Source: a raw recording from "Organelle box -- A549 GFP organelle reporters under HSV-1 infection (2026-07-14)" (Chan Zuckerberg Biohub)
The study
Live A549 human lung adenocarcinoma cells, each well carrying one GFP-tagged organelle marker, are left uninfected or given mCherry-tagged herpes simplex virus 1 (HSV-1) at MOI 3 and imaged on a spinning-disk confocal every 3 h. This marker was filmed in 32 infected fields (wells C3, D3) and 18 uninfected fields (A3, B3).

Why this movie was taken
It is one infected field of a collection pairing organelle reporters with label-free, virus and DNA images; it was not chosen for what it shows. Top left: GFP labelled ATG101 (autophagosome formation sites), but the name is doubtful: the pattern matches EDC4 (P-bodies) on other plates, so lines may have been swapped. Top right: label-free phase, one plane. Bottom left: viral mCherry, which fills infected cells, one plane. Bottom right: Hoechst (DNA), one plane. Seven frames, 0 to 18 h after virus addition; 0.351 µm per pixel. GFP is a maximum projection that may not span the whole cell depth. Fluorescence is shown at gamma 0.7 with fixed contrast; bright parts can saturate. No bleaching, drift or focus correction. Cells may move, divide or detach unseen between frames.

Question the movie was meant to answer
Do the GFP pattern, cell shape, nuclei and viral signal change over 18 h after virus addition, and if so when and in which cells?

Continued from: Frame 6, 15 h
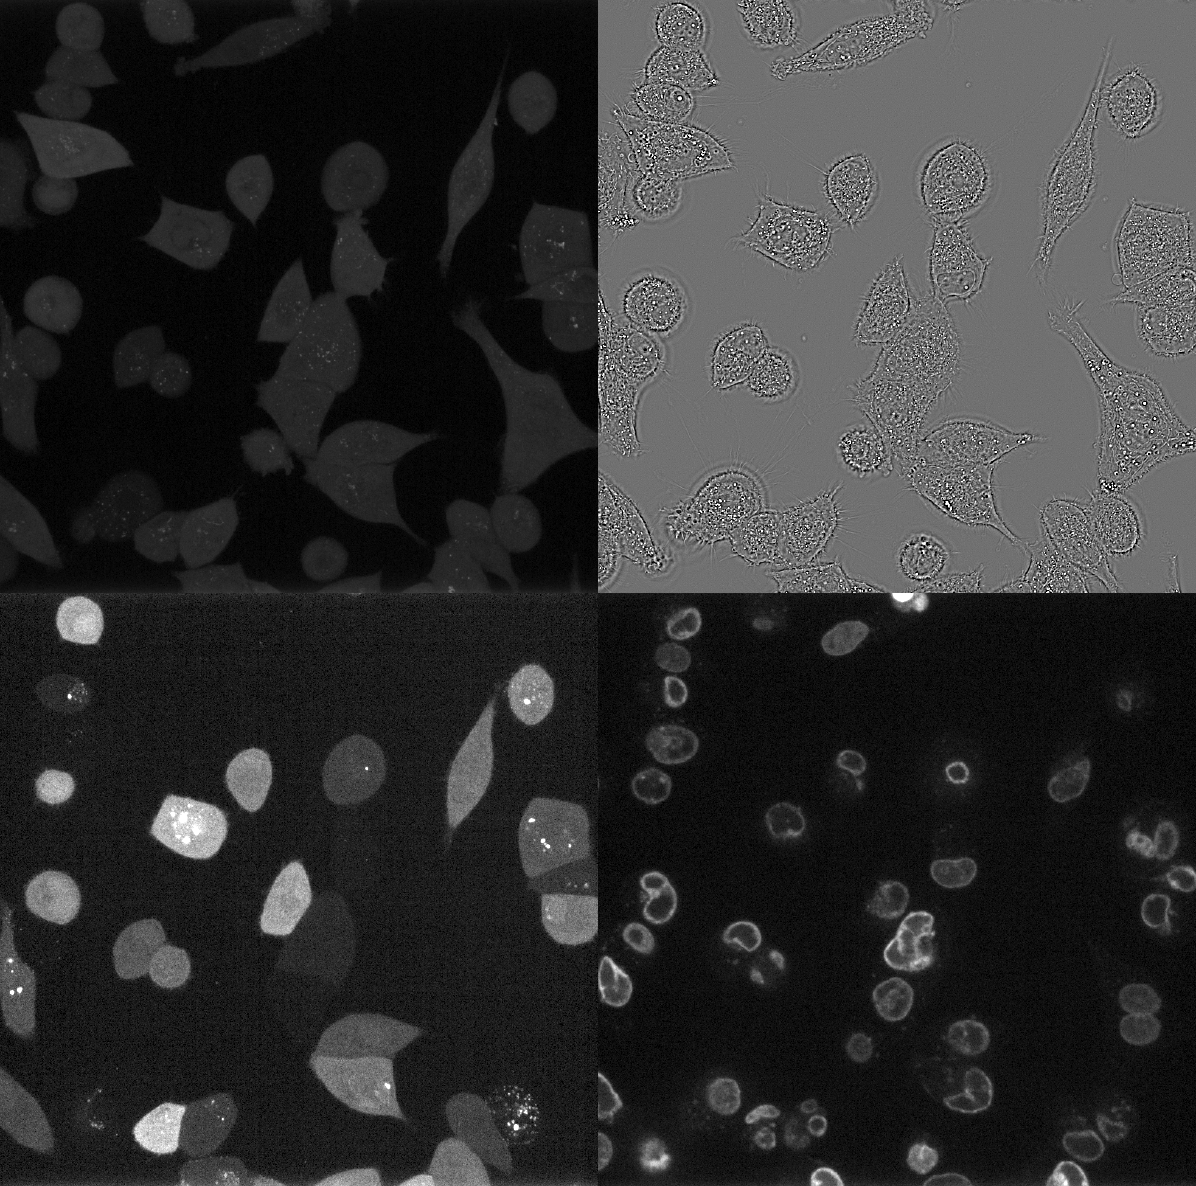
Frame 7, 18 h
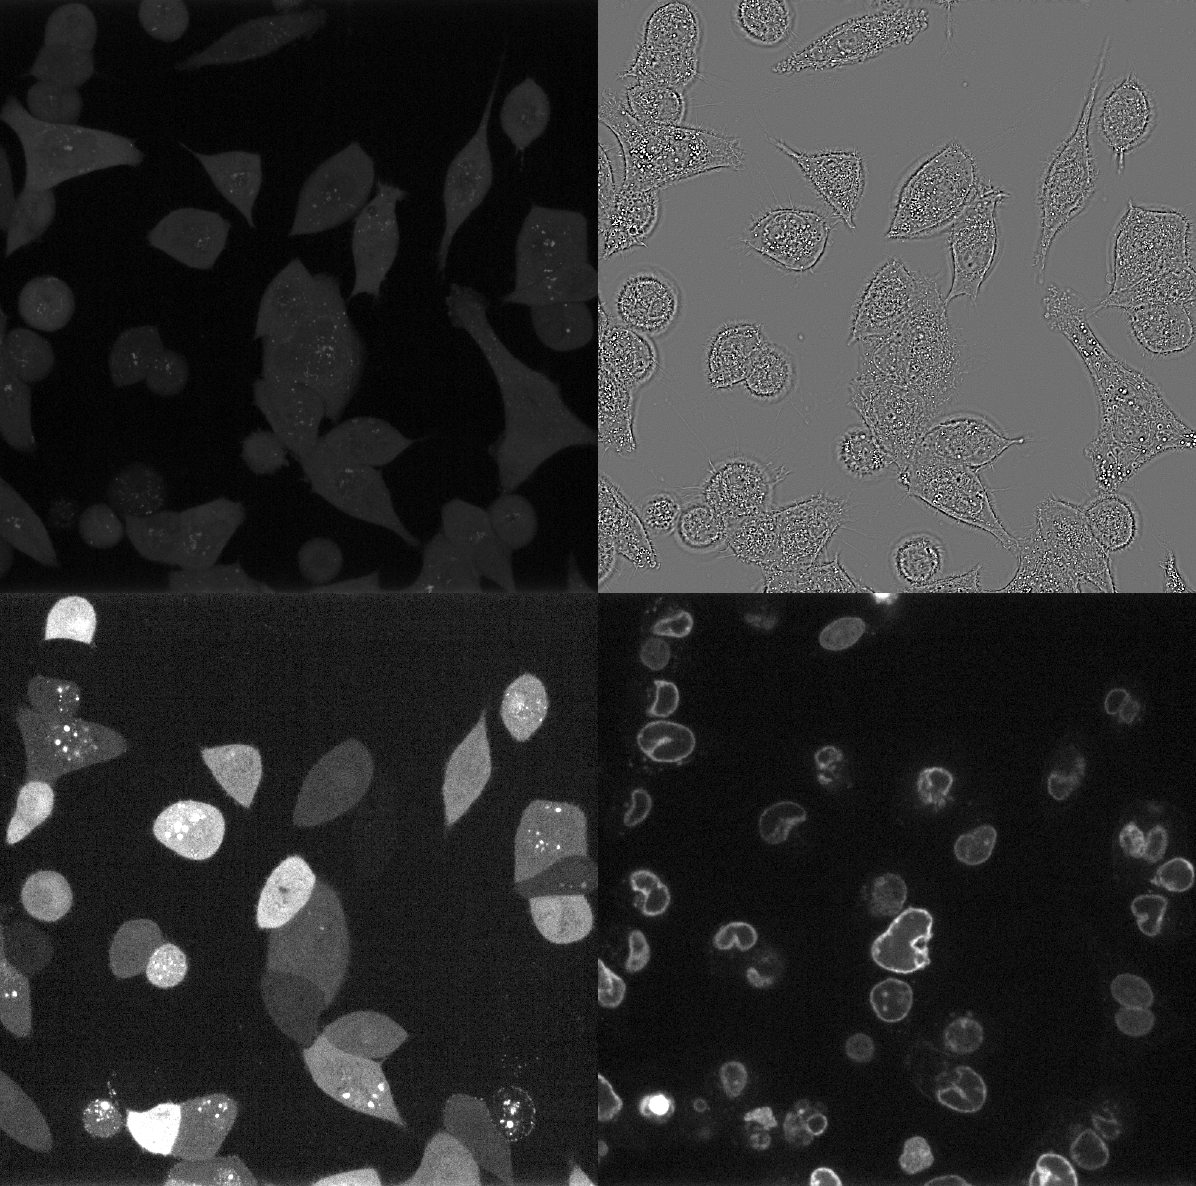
HSV-1 has now openly taken over the central cell. Its clear rise in mCherry, together with merging of its lobed chromatin rims into one large hollow outline, strongly supports the 15 h reading. The neighbour below it is also turning positive, as is the broad upper-left cell, whose nucleus is now clearly rimmed and overlain by large mCherry foci. At 15 h that cell had partly marginated chromatin with only specks and a trace of mCherry, so remodelling was visible while the reporter was barely detectable. These late starts could be lagging primary infections or, by this hour, secondary spread.

Infection still does not dictate shape: the formerly angular cell has smoothed into an oval, the large round positive cell has elongated, and a teardrop-shaped positive cell has become triangular. The small partner of the left-hand pair gains mCherry foci, possibly viral protein concentrating in vesicles or aggregates, and both members now hold clustered GFP foci.

The central cell keeps its GFP puncta despite clear mCherry, so infection has not dissolved them. The broad right-hand cell remains negative with two smooth nuclei. A small round body with condensed DNA, lower left, is probably dying, but there is no widespread lysis at 18 h.

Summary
HSV-1 reprogrammed most of these A549 cells over 18 h, but asynchronously. At 0 h the cells were spread, with oval, textured nuclei, fine GFP puncta and no viral mCherry. By 3 h many had lost puncta, as cells in two of three uninfected fields did. By 6 h many had rounded onto retraction fibres, a few nuclei had chromatin rims, and mCherry was only a faint haze in one cell and specks in another. From 9 h mCherry filled many cells while chromatin thinned to rims around dark interiors, as expected if viral replication compartments push host DNA outward (PMC6832731). In other work, these compartments are where viral genomes are copied and late genes transcribed. Between 12 and 18 h expression strengthened and late cells joined: the central cell's nucleus hollowed by 15 h with its first faint mCherry, which rose clearly by 18 h. Several rounded cells respread despite infection, and widespread lysis did not occur. At least two cells, the broad binucleate right-hand cell and the elongated top cell, still had smooth nuclei and background mCherry at 18 h.

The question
The movie, read beside three uninfected fields, answers it mostly. Virus and nuclei are clear: mCherry emerges at 6 h, is widespread by 9 h and reaches late cells by 18 h. Chromatin rims appear from 6 h and are common from 9 h; hollow nuclei stay rare in uninfected fields, and two negative cells here keep smooth nuclei. Shape also changes with infection: rounding is strongest around 6 to 9 h, begins before most mCherry and partly reverses from 9 h. Cell cover falls from about 57% to 33%, whereas uninfected cells keep spreading, some dividing, to about 90%. GFP is partly resolved. Early puncta loss is not specific to infection. Puncta persist in the central cell even after infection, and their density does not fall with mCherry at 9 to 12 h. Coarser clusters and transient threads appear in infected fields. Diffuse GFP falls by about 40% here but does not fall over 18 h in two of the uninfected fields by more than about 15%, and rises in the third. Simple bleaching is therefore unlikely, and host shutoff (PMC7925104) is a plausible cause. Marker identity remains uncertain.

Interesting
1. Nuclear remodelling starts before or alongside detectable mCherry: the diagonal cell has a rim at 6 h without a clear reporter signal, and the central cell hollows at 15 h as a faint haze appears. The reporter may lag replication or be less sensitive. I am fairly confident that the two start close together, less of the cause. Staining ICP4 and ICP8, with and without a viral polymerase inhibitor such as acyclovir, at matched times would test this.

2. Rounding is reversible: cells round at 6 h become angular, triangular or elongated by 12 to 18 h while expressing mCherry. The three uninfected fields do not show the mass rounding and two other infected fields do, so handling alone is unlikely. Adhesion may be lost early and rebuilt; whether entry or viral gene expression causes the loss is open. Compare UV-inactivated virus, imaging every 10 minutes with paxillin and actin labels.

3. GFP threads appear transiently, in two cells at 3 h, the lemon-shaped cell at 9 h and the central cell's neighbour at 12 h, and coarser GFP clusters follow late in infected cells, including the right-edge cell and the left-hand pair. A second field of the same infected well also forms threads at 9 h; no comparable network was seen in uninfected fields. GFP and mCherry foci overlap no more than expected by chance, so bleed-through is an unlikely explanation. Reformed P-bodies, stalled autophagy structures or marker redistribution remain possible. Confidence is moderate for the pattern and low for its identity. Genotype the line, co-stain EDC4, DCP1A, LC3 and vimentin or tubulin, and use a vhs-null virus to test whether vhs drives the late change.

